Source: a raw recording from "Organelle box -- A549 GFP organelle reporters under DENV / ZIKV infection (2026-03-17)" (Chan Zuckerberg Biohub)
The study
Live human lung adenocarcinoma A549 cells, each well carrying one GFP-tagged organelle marker, were imaged in 3D every 6 h on a spinning-disk confocal, uninfected or after addition of dengue or Zika virus.

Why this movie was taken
It is one of nine fields from dengue well C4 with the SLC3A2 marker; 17 fields from uninfected wells A4 and B4 share the layout and fixed contrast. Nobody chose it for what it shows, and it may be uneventful. Left: GFP-SLC3A2, a plasma membrane marker, as a maximum projection that may not span the full cell depth (reduced in size, gamma 0.7; brightest parts can saturate). Right: label-free phase of the same field, one plane, reconstructed from brightfield. Scale 0.353 µm per pixel. Five frames, at 0, 6, 12, 18 and 24 h after the first; filming began a few hours after virus was added, exact delay and dose not given. No channel reports which cells are infected. Cells can move, divide or detach unseen between frames. Bleaching, drift and focus are uncorrected; fields of one well may overlap and are not independent replicates.

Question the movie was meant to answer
Do plasma membrane marker signal, cell shape, cell number or phase appearance change over 24 h in a dengue-exposed well, and does any change differ from uninfected wells?

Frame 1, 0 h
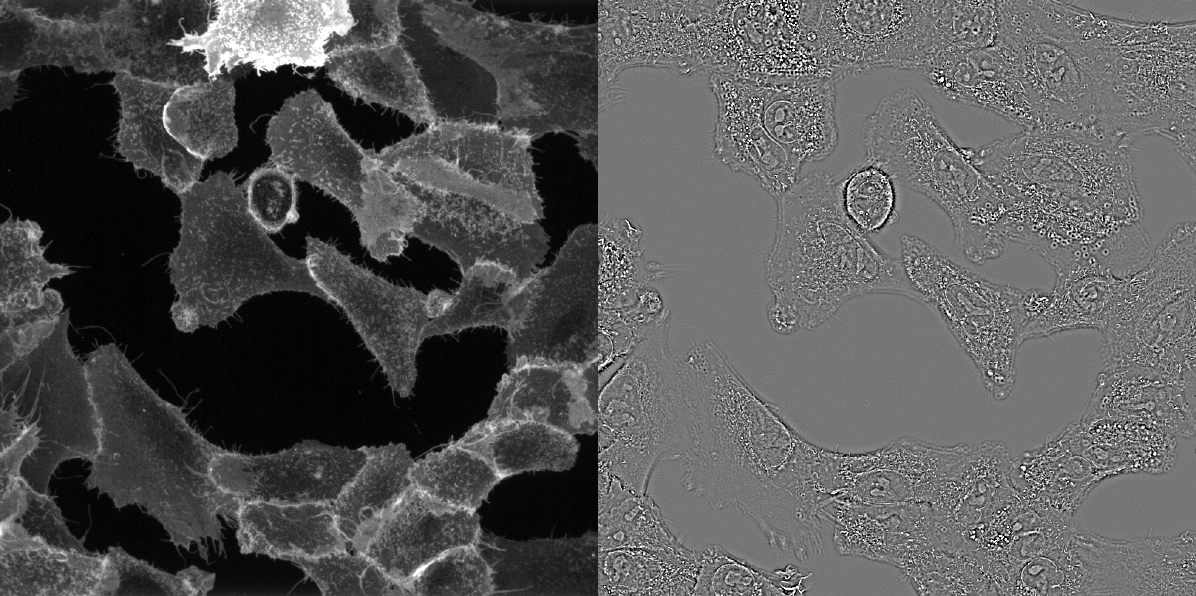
These A549 lung epithelial cells carry GFP on SLC3A2 (CD98hc), a single-pass glycoprotein that partners amino-acid transporters such as LAT1 and also associates with β1 integrins. The tag therefore outlines the surface through which the cells feed, adhere and move. In other work, dengue virus enters by endocytosis, replicates on remodelled ER and releases progeny over roughly a day. This series asks whether that burden changes the surface marker, cell shape or survival, although nothing here identifies infected cells.

At this first time point the cells form a subconfluent, mostly well-spread layer with open substrate between islands. SLC3A2 covers their surfaces and picks out short dots and ridges, probably microvilli and small folds, plus fine filopodia or retraction fibres at free edges. It is brighter where neighbours meet, as expected when two membranes abut or overlap. Phase shows intact nuclei with nucleoli and granular cytoplasm. One cell near the centre has rounded up, with a ring of marker, some internal signal and a small bleb; it could be entering mitosis or detaching and dying. One cell at the upper edge is far brighter, probably from higher tagged-protein expression or greater thickness. Neither exception can be attributed to dengue this early.

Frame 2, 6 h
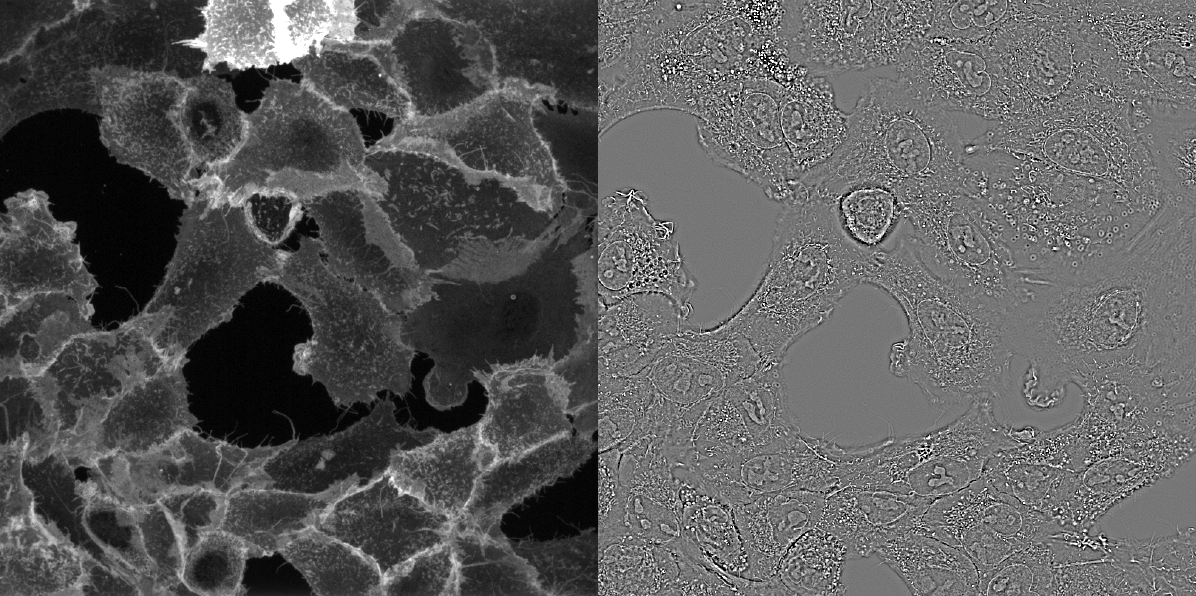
Over these six hours the A549 cells have spread and migrated into much of the open substrate, which falls from about 29% to 13% of the field, joining islands into a more continuous sheet. Broad lamellae now overlap neighbours, where SLC3A2 appears as brighter strips, probably because membranes stack in the projection. The very bright cell at the upper edge has probably divided: where one large nucleus was visible at 0 h, a saturated SLC3A2 seam now separates two equally bright territories, each with its own nucleus. The mitosis fell between frames, but shared high expression suggests sisters. The surface keeps its microvillus-like dots and ridges, with no obvious general loss or internalisation of marker.

A rounded cell remains at nearly the same central site, still ringed by SLC3A2 and now hemmed in by spreading neighbours. If it is the same cell, ordinary mitosis, usually about an hour, becomes unlikely; mitotic arrest, poor attachment or slow death fit better. Several cells are dark over their nuclei, probably because the projection misses their upper membrane.

A cell at the left-hand edge carries a cluster of perinuclear droplets or vacuoles beside an intact nucleus, while it still extends into the gap. Continued spreading and division suggest a healthy layer with no clear cytopathic effect, although infection could still be silent.

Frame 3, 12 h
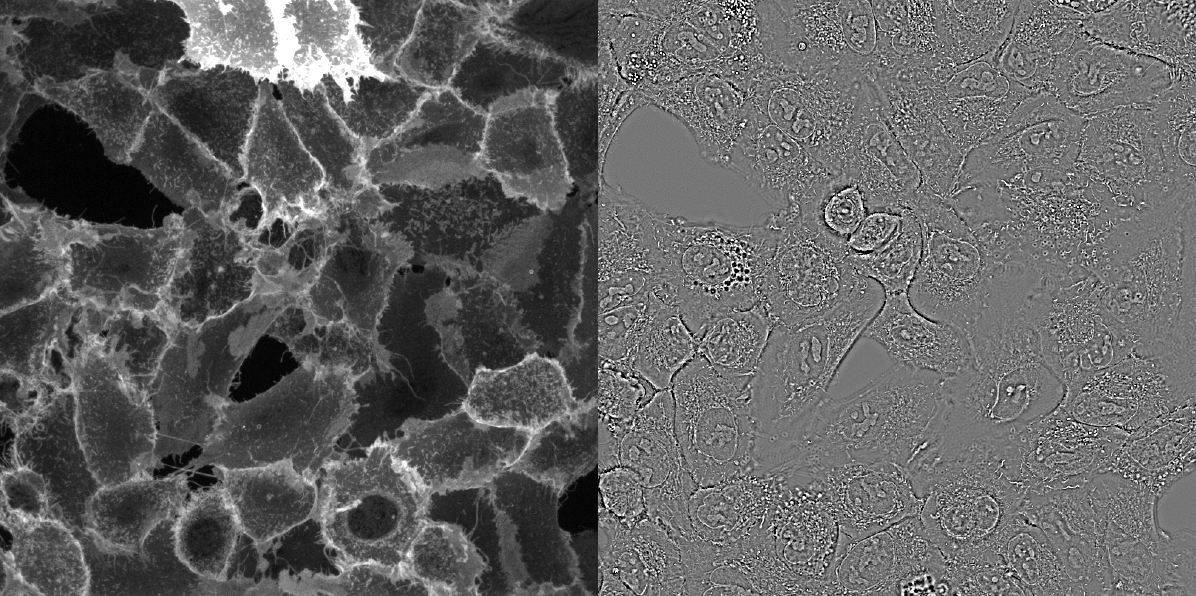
The A549 cells have kept closing the layer, leaving only about 4% of the field open. The large central gap has shrunk to a small opening, and the cells are packed more tightly, many with smaller outlines. Phase shows roughly 50 nuclei against about 30 at 0 h, so division probably contributed alongside migration, although cells entering the field could also raise the count. SLC3A2 still marks microvillus-like texture, overlapping lamellae and cell borders, with no general loss.

Where the rounded cell sat, two small, compact cells now lie side by side, with structures resembling nuclei. Each has a marker-poor middle with SLC3A2 around it, much as the single rounded cell had, probably because these tall cells are caught in cross-section. Delayed division of that cell would explain the pair and weaken the slow-death reading, but its identity is unproven. Fine marker-positive strands nearby are probably retraction fibres or protrusions.

The two very bright sister-like cells at the upper edge stay joined along their seam, each with a nucleus. A cell below the left-hand gap has conspicuous perinuclear droplets or vacuoles; it is probably the droplet-bearing cell from the left edge at 6 h, moved inward and with larger droplets, rather than a newly affected one. Another refractile, droplet-like cluster touches the lower edge. Neither can be tied to dengue. Growth continues without widespread cytopathic effect.

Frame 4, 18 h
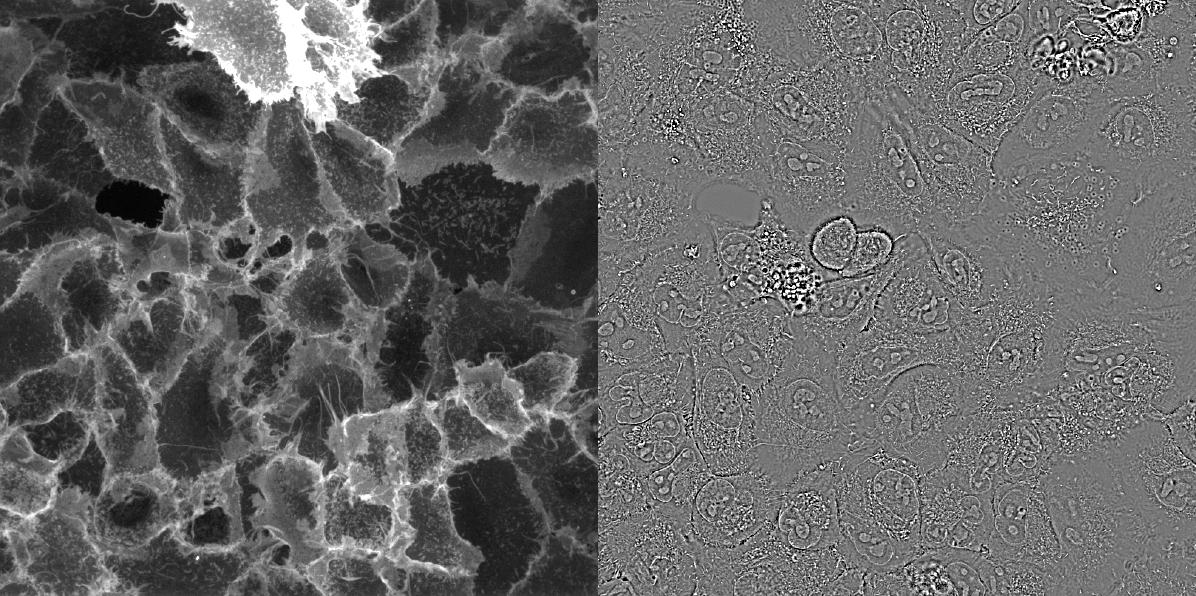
The A549 cells have almost sealed the layer; under 1% of the field remains open. The small central gap has closed and the large one on the left has shrunk to a remnant, as spreading margins converge and overlap. SLC3A2 still marks borders, overlaps and microvillus-like dots, with no general withdrawal from the surface.

The compact pair remains rounded, with sharp phase edges and marker-poor middles rimmed by SLC3A2, so these are still tall, poorly spread cells. Healthy daughters usually respread within an hour or two, so simple delayed division now explains it less well; poorly attached or stressed cells fit better. Beside it lies a dense, angular mass packed with large droplets or vacuoles, perhaps the droplet-bearing cell from 12 h. A smooth, intact nucleus sits at its edge, so the mass may be droplets crowded to one side, or stacked neighbouring cells, and need not mean a shrinking, dying cell.

Near the upper right, new refractile, bleb-like bodies probably represent one or more dying cells or their remains. The SLC3A2 projection shows no matching outline, which suggests they sit above the imaged layer. Such isolated stress or death could follow infection, but also occurs in crowded uninfected cultures. Most cells keep intact nuclei, so there is no widespread cytopathic effect.

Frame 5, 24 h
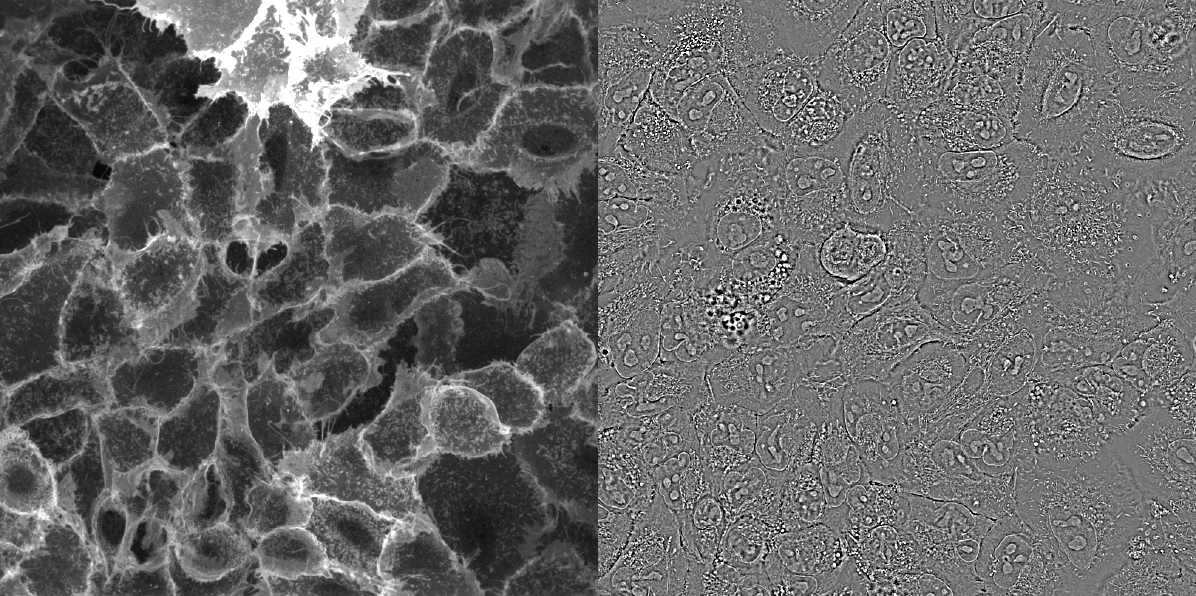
By 24 h the A549 cells have sealed nearly all the left-hand gap, and many are now smaller and more polygonal or domed, particularly low in the field. Phase shows more than 60 nuclei, about twice the number at 0 h, so the population has probably kept dividing, with some entry from outside. The very bright group at the upper edge now has at least three territories separated by saturated seams, over three close nuclei, so one of the two earlier cells has probably divided again. SLC3A2 draws more continuous borders where membranes abut or overlap, and still covers surfaces with microvillus-like dots, so no general loss from the plasma membrane is evident. The dim cleft right of centre carries signal above bare substrate, so it is a low-expressing or deeper cell rather than a new hole.

The compact pair now shares a notched outline in phase, but two nucleus-like areas remain, and an SLC3A2 strand runs between its two marker-poor halves. Two rounded cells pressed together fit best; the partition argues against fusion, and engulfment is possible but less likely. The droplets now spread around two apparently intact nuclei, weakening the idea of terminal contraction. Most bleb-like bodies at upper right have gone, probably detached or cleared, though a blurred clump beside a nucleus there may be a remnant.

No widespread cytopathic effect appears over 24 h, but silent infection remains possible: in other work A549 cells that were all dengue-infected showed no obvious change in morphology at 28 h (PMC3966871).

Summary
A549 epithelial cells feed and adhere through a surface rich in SLC3A2, which partners amino-acid transporters and β1 integrins. Over 24 h this dengue-exposed layer behaved mainly like a growing epithelial culture. At 0 h, islands of spread cells bordered open substrate, about 29% of the field. By 6 h, lamellae had advanced into the gaps and overlapped neighbours (13% open), and the brightest cell had probably divided into two. By 12 h the central gap was nearly closed (4%) and nuclei had risen from about 30 to about 50. By 18 h only a remnant of the left-hand gap was obvious, and by 24 h the layer was nearly sealed, with more than 60 nuclei, many smaller, polygonal or domed cells, and at least three very bright cells where there had been one. SLC3A2 stayed on surfaces, borders and microvillus-like projections throughout. Exceptions were local: a rounded cell at 0 and 6 h, a compact pair at its site from 12 h, droplet-filled cells from at least 6 h, and bleb-like, probably dying material at 18 h that was mostly gone by 24 h.

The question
The movie answers the question in part. Within this well, cell shape and coverage clearly change: spread cells with free edges become a crowded sheet by 18 to 24 h. Visible nuclei about double by a hand count; the bright group makes division likely, although no mitosis was caught and entry into the field may add cells. SLC3A2 forms a more continuous border network without general loss: its median level over cell-covered area ends about 20% above the start, uncorrected for focus, bleaching or overlap. Phase shows mostly intact nuclei, with isolated droplets and blebs.

Four uninfected fields from both control wells behave similarly. Their open substrate falls (for example from about 50% to 22%, and 38% to 5%), their covered-area SLC3A2 median rises by about 2 to 30%, and compact, sharp-edged cells and a droplet-filled cell also occur. No dengue-specific difference is therefore evident, but a small one cannot be excluded: only these fields were compared, starting densities differed and infected cells are unmarked. In other work, fully dengue-infected A549 cells looked like mock-infected cells at 28 h (PMC3966871), so normal appearance does not show absence of infection.

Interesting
1. A rounded cell (0 and 6 h) and then a compact pair (12 to 24 h) occupy one site. Both have marker-poor middles rimmed by SLC3A2, as expected of tall cells cut in cross-section. This could be delayed division with failed respreading; engulfment is less likely, because a marker-positive partition and two nucleus-like areas remain at 24 h. The persistence is clear; identity and mechanism are uncertain. Imaging every 5 to 10 min with DNA and viability dyes, and viewing the full z-stack, would separate these.

2. Large droplets lie in a left-edge cell at 6 h, probably the same cell further inward at 12 h, then in a dense mass beside an intact nucleus at 18 h and around two nuclei at 24 h. They could be lipid, swollen endosomes or stress vacuoles. That this is one lineage is only likely. A link to dengue is a guess, weakened because an uninfected field also holds a droplet-filled cell at 24 h. Lipid and lysosome dyes plus viral envelope or NS3 staining, with counts in all uninfected fields, would test it.

3. A broad, dim cell right of centre, with sparse, elongated surface ridges, seems to persist from 6 to 24 h while neighbours crowd. It could be polyploid or senescent, or simply flat. Confidence is low to moderate; tracking, DNA content and β-galactosidase staining would help.

